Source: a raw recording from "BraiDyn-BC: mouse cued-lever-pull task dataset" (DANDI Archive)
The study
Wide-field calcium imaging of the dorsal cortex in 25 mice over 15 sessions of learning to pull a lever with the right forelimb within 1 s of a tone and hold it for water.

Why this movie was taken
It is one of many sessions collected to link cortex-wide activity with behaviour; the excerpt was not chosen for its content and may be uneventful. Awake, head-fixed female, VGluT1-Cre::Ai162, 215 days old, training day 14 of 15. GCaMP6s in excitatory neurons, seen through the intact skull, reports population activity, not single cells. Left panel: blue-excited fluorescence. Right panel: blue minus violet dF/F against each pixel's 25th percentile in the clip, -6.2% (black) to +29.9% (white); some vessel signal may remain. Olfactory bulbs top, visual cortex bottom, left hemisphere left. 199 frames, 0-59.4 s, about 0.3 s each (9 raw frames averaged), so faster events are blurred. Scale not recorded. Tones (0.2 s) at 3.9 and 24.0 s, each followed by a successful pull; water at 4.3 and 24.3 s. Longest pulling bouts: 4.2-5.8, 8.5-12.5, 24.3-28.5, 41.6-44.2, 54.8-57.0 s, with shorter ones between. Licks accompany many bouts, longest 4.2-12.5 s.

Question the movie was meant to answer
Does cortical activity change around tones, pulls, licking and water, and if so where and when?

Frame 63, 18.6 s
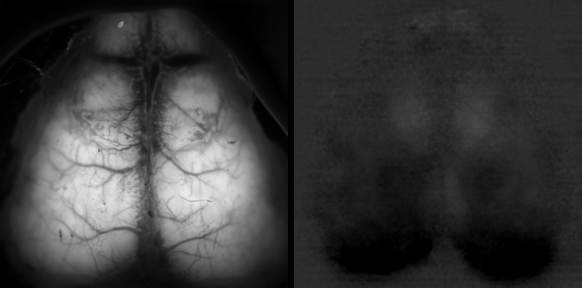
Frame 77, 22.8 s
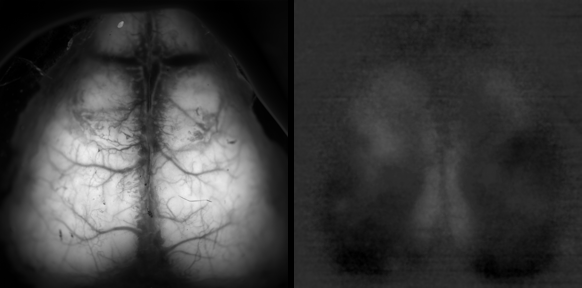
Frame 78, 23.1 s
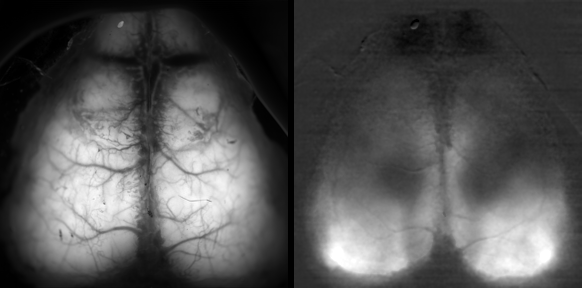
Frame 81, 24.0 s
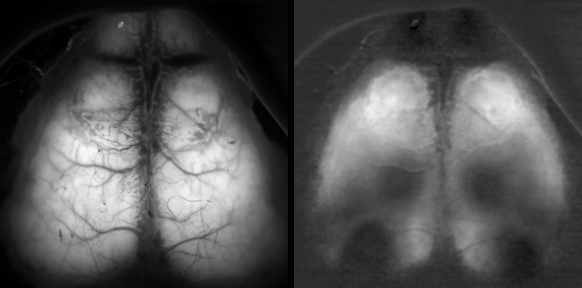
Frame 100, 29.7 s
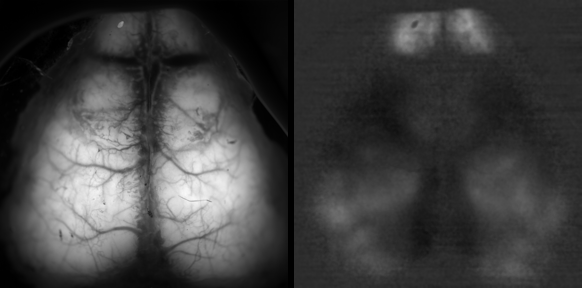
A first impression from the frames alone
Activity passes from back to front in about 0.9 s, leaving a dark visual core inside a brighter rim. Seen: visual cortex leads at 23.1 s. By 23.7 s the centre of each visual territory is dark while a surrounding rim, retrosplenial and frontal cortex are raised. At 24.0 s frontal cortex dominates while the paired limb-trunk patches stay quiet. Inference: the dark core is probably primary visual cortex and the rim higher visual or border areas that fire longer. The activity seems to route around limb-trunk cortex along the midline, unlike a uniform spreading front. It ends as the tone and cued pull begin, so the frontal surge there may partly belong to this earlier event.

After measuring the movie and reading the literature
Visual cortex flash before a frontal action surge
In one quiet moment before a tone, the visual areas on both sides of a mouse's brain lit up together and dimmed first near their centre, and the strong frontal brightening that followed came with the lever pull, so one wave passing forward is not shown.

Three tests that this claim needs could not be run: 30 Hz onset order, atlas or retinotopic registration, and eye or pupil video. What follows is one event at 0.3 s resolution, with five other movies for comparison.

A head-fixed mouse is quiet (load sensor 0.3 of average over 22-24 s), 0.9 s before its next tone, when both visual cortices light up. In one frame V1 climbs from about -4% to 23-26%, and retrosplenial cortex rises with it. By 23.7 s the middle of each visual territory is near baseline, while its medial border and the midline strip stay bright. At 24.0 s frontal and lateral cortex dominate. The first reader's description is right.

The obvious refutation fails: core-first loss is present in blue alone, and the estimated violet fall is shared by core and rim. The peak-to-residual correlation runs from +0.97 to -0.34 over 0.9 s, lower than in 98% of 44 other rising frames. But the lateral rim decays almost like the core, and only 4 of 18 scorable bursts show the reversal, 2 of 18 by the strictest version. It is an occasional pattern, not a rule. Calling the core V1 and the rim higher areas is inference.

'Passes from back to front' is weaker. Posterior pixels all reach half-maximum in one frame; 0.3 s averaging could hide an order, and could merge successive events, but it cannot create the frontal-after-visual order. The excerpt's baseline and contrast do not create it either. In task movies 8 of 9 large frontal surges lay within 0.5 s of a pull (2.1 expected, p = 0.0004), and 6 of 9 had no visual step. All 3 of 19 bursts followed by a frontal rise above 20% also had a pull. I therefore favour a visual-retrosplenial burst plus a separate surge tied to tone and pull.

Evidence against that reading is real. Frontal cortex rises a little after bursts in general (3.0%, 18 bursts, p = 0.005); it was at 11% here before the tone; 63 of 71 task pulls had no large surge; and at rest 0 of 6 surges were near a pull, three of them with V1 rising in the same frame. A weak forward link is not excluded. Bursts did not significantly predict pulls (9 of 18, p = 0.15).

The source paper describes pull-locked activity, not these events, in the text read. Spontaneous V1-retrosplenial pairing is known (PMC12894671). What remains new is the occasional core-first reversal, cause untested. Interictal-like activity of GCaMP6 lines (PMC5604087) stays a caution, most of all for the frontal surges at rest.

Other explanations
Rival 1: one forward-conducted event. For: frame order here; above-chance frontal rise after bursts (3.0%, p = 0.005, 18 bursts); 2 events in rec_16130949. Against: posterior onset in one frame; only 3 of 19 bursts had a large frontal rise, all with a pull; 6 of 9 task surges without a burst. About 0.25.
Rival 2: the burst predicts the pull. 9 of 18 task bursts had a pull within 1.5 s; 6.4 expected with all recorded pulls, p = 0.15 (5.3 and p = 0.058 with a shorter pull list). Not supported, not excluded.
Rival 3: blood or correction artefact. Against: blue alone shows it; violet drop shared by core and rim. Below 0.05.
Rival 4: motion, splice or display. Against: checks. Below 0.02.
Rival 5: interictal-like events of some GCaMP6 lines, brief and bilateral (PMC5604087); Ai162 is tTA2-based (established knowledge). Against: those are mostly antero-lateral. The large brief frontal surges, including the 6 at rest, fit that description better than the visual burst does. No field potential; untested. About 0.1 for the visual burst, 0.15 for the frontal stage.
Rival 6: eye movement, blink or stray light. Darkness and light shield; eye video not available. Untested.

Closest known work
Nearest: PMC12894671 (opened): awake-mouse voltage imaging; about 5 Hz bouts in V1, spontaneous and evoked, with similar activity in retrosplenial cortex about 18 ms later. Same: spontaneous V1-retrosplenial pairing. Differs: voltage, oscillation, no task training. Left as new: only the core-first reversal, in 4 of 18 bursts.
PMC4458613 (opened): gratings evoke V1, retrosplenial and M2/cingulate responses, the last later than V1. Differs: stimulus-driven averages.
PMC6510533 (opened): bilateral ongoing fluctuations, strongest near the midline. No such sequence in passages read.
PMC5604087 (opened): epileptiform flashes in GCaMP6 lines, mostly antero-lateral.
PMC5550430 (opened): drug-induced V1 events start as standing waves with homotopic foci; epileptic.
PMC9671502 (opened): activity before self-initiated lever pulls; visual cortex the least early predictor.

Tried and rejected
Blood origin of the dark core (rejected). Motion, duplicates, saturation (rejected). A smooth front (not supported at 0.3 s). A uniform rim (only partly). Reversal as a general feature of bursts (rejected: 14 of 18 fail the -0.3 criterion). Burst-pull coupling (not significant). A claim I first made, that 12 of 15 surges had no preceding visual step, is narrowed: it left out the same frame, and 3 of those 12, all at rest, had V1 rising with the surge. 'All 9 task surges at pulls' is narrowed to 8 of 9. Limits: one burst is too near a clip end to score, others have shortened look-ahead, the detector counts some slow bursts, and V1 boxes in other mice were placed by symmetry.

